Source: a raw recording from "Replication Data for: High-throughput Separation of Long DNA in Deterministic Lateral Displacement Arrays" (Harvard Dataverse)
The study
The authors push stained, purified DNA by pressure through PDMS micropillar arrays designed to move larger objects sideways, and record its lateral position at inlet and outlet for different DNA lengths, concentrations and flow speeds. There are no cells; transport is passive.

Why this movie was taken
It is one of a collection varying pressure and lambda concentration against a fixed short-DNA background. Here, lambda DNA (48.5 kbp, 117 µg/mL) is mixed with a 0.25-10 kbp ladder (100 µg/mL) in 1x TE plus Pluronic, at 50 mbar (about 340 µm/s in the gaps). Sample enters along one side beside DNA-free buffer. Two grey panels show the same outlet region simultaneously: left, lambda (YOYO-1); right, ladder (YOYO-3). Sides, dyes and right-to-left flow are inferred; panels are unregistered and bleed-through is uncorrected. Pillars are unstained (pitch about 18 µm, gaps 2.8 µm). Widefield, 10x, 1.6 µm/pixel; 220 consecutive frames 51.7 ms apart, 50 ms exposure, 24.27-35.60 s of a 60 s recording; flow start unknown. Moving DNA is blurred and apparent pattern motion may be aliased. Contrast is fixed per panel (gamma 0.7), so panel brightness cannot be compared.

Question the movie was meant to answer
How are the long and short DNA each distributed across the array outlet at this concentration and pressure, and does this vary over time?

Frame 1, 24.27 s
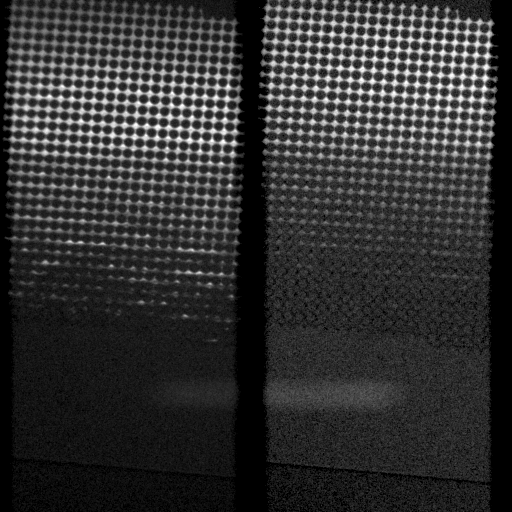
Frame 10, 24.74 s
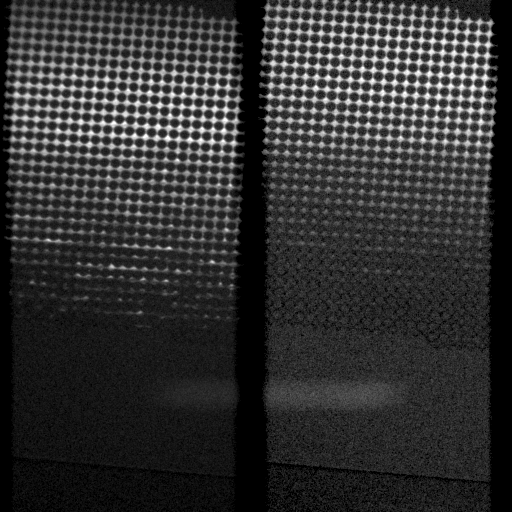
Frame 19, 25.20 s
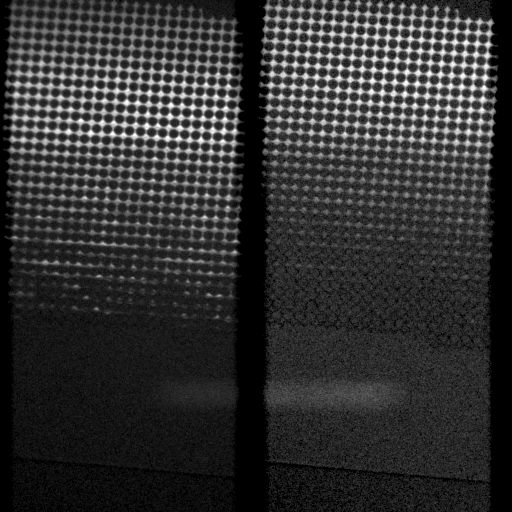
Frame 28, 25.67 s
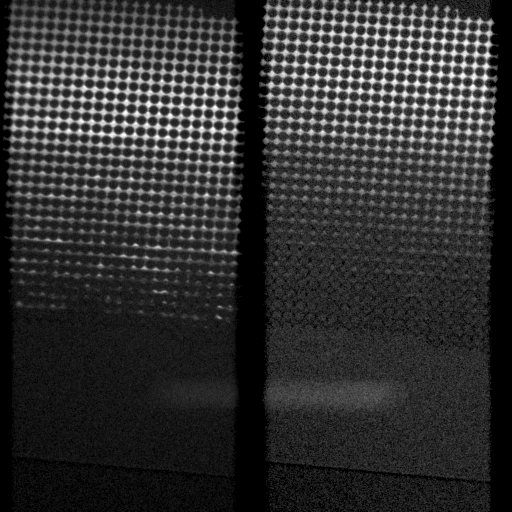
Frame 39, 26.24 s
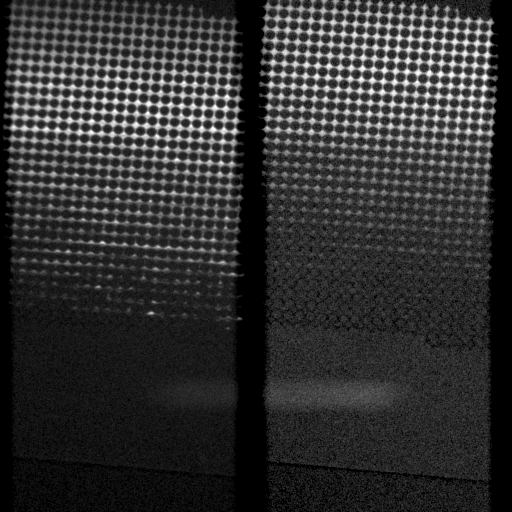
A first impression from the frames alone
Lambda travels as multi-pillar packets that hold together across much of the view. Seen: streaks several pillars long move along one lane at about 200 µm/s and mostly keep their length. One reaches the downstream edge with its core intact (frames 50-78). Known: an extended lambda molecule is about one pillar pitch long, and separate molecules in pillar shear should disperse. Inference: transport is collective, perhaps through entangled clusters that behave as larger objects and so reach the far lanes. A lane-by-lane supply pulse is the main alternative.

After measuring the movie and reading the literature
DNA leaves the pillar array in loose bursts
Long DNA leaves the pillar array in bursts a few pillars long that drift along one lane; three hand-followed bursts kept a bright core while lengthening somewhat, and whether anything binds the strands together could not be tested.

The tests that would show a cause could not be run. There is no two-colour lambda mix, no inlet footage was examined, and the view covers about 345 µm of a 23 mm array. An automatic census of packet lengths failed its own control, so persistence rests on hand-followed examples.

What is seen: lambda leaves the array in bursts a few pillars long that travel along one lane at 173-245 µm/s. Three of three bursts followed in a co-moving window kept a bright core. All three also lengthened, by 10-26% in rms width against 8% for a thin control; the smallest change is hardly different from the control. The reader's example, in frames 50-78, changed least at half height (2.3 to 2.45 pitches). A cruder measure kept length within 25% in only 1 of 6 wide streaks, though it jumps between internal tracks. Zoomed views show tracks that separate, merge or lag, so the bursts are not rigid objects.

Other movies cut both ways. At 100 mbar, excess length is present in 11 of 11 lanes at 230 µg/mL and in 6 of 15 lanes at 3.7 µg/mL; it is absent in 0.07-overlap DNA at 10 mbar (0 of 15). Bursts therefore do not require a sample above overlap. But they are longer in the concentrated sample, and the one dilute burst I followed split within a few frames of its longest extent, unlike the reader's. Speed, density and lane position differ between these movies, so concentration is not isolated.

The proposal that clusters reach far lanes because they behave as larger objects is not shown. The four outer lanes analysed have near single-streak correlation length, although the reader's best packet is itself in an outer lane.

I favour patchy supply or upstream hold-up, with molecules on similar streamlines staying near one another. This is inferred. Chance neighbours remain possible: simulated independent molecules reproduce the measured pattern correlation if speed spread is 10-15%.

Processing is an unlikely source. Frames are consecutive and unduplicated, blur is 0.5-0.7 pitch, movement is below one pitch per frame, and smoothing is 0.5 pixel (a check and metadata). My own one-pitch smoothing widens everything, but thin streaks measured the same way stay narrow. The excerpt could over- or under-represent bursts, being 11 s of a 60 s recording.

The nearest paper opened is the source, PMC9611613, which already proposes transient 'super-molecules' and reports stream pulsing for longer DNA at high speed. What is left as new is a modest description of single-lane bursts at low speed, without a mechanism.

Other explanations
1. Transient entangled or hydrodynamically coupled groups (the reader's reading, and the source authors' conjecture). For: longer at higher concentration; A persists while the one followed dilute burst broke up. Against: internal relative motion, and bursts well below overlap. The added claim that clustering takes DNA to far lanes is not shown: outer lanes have the shortest correlations in 4 of 4 and many thin tracks, although A itself is in an outer lane. Probability 0.25.
2. Chance neighbours moving independently. For: upstream-downstream pattern correlation (median 0.60, lanes y225-302) lies between simulated independent molecules with 10% (0.68) and 15% (0.53) speed spread; clusters of four with 20-25% spread also fit (0.64-0.58), so the test does not discriminate. Outer lanes resemble single streaks. Against: independently placed molecules should give single-object correlation length, exceeded in 4 of 8 lanes. Probability 0.2.
3. Device-wide pressure or supply pulse: neighbouring lanes not consistently synchronised. Under 0.05.
4. A short pulse made at the inlet: would have to survive ~23 mm of array; inferred unlikely, inlet not examined.
5. Blur, aliasing, averaging or excerpting: see full report. Under 0.03.
6. Concatemers: splitting and heat treatment argue against. Under 0.05.

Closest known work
Nearest: PMC9611613 (opened; source). Same data, 'super-molecule' conjecture, T4 stream pulsing at high speed; it does not report single-lane lambda bursts at 50 mbar or in dilute lambda in the text read. PMC10893274 (opened passages): device-scale waves in 400 µg/mL lambda at high speed; same polymer, but not single-lane. PMC10603618 (opened passages): waves and microscopic fluctuations with onset at high Deborah number. PMC5430809 (search result only): elastic turbulence in entangled DNA in a rheometer. Left as new: a measured length and short-range persistence of single-lane bursts at low speed, with no mechanism.

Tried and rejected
Automatic ridge census: control failed (thin tracks 'widened' in 40 of 40 main, 47 of 47 at 230 µg/mL), so its widths, speed spread (0.5-0.7) and predicted growth (17-24 pitches) were not used. Single-frame width slopes: contradictory signs. Plain spatial autocorrelation: biased short by noise in dim movies; replaced by a check. Long-distance correlation at 10 mbar: random lags. Poisson simulation: not discriminating. Ladder panel follows the same pattern (r 0.51-0.79, slope 0.18-0.27), but bleed-through is uncorrected, so carriage of short DNA cannot be judged. Integrated brightness includes neighbours, so molecules were not counted. My earlier draft said the dilute burst refuted the reader and that the far-lane idea was backwards; both were too strong.

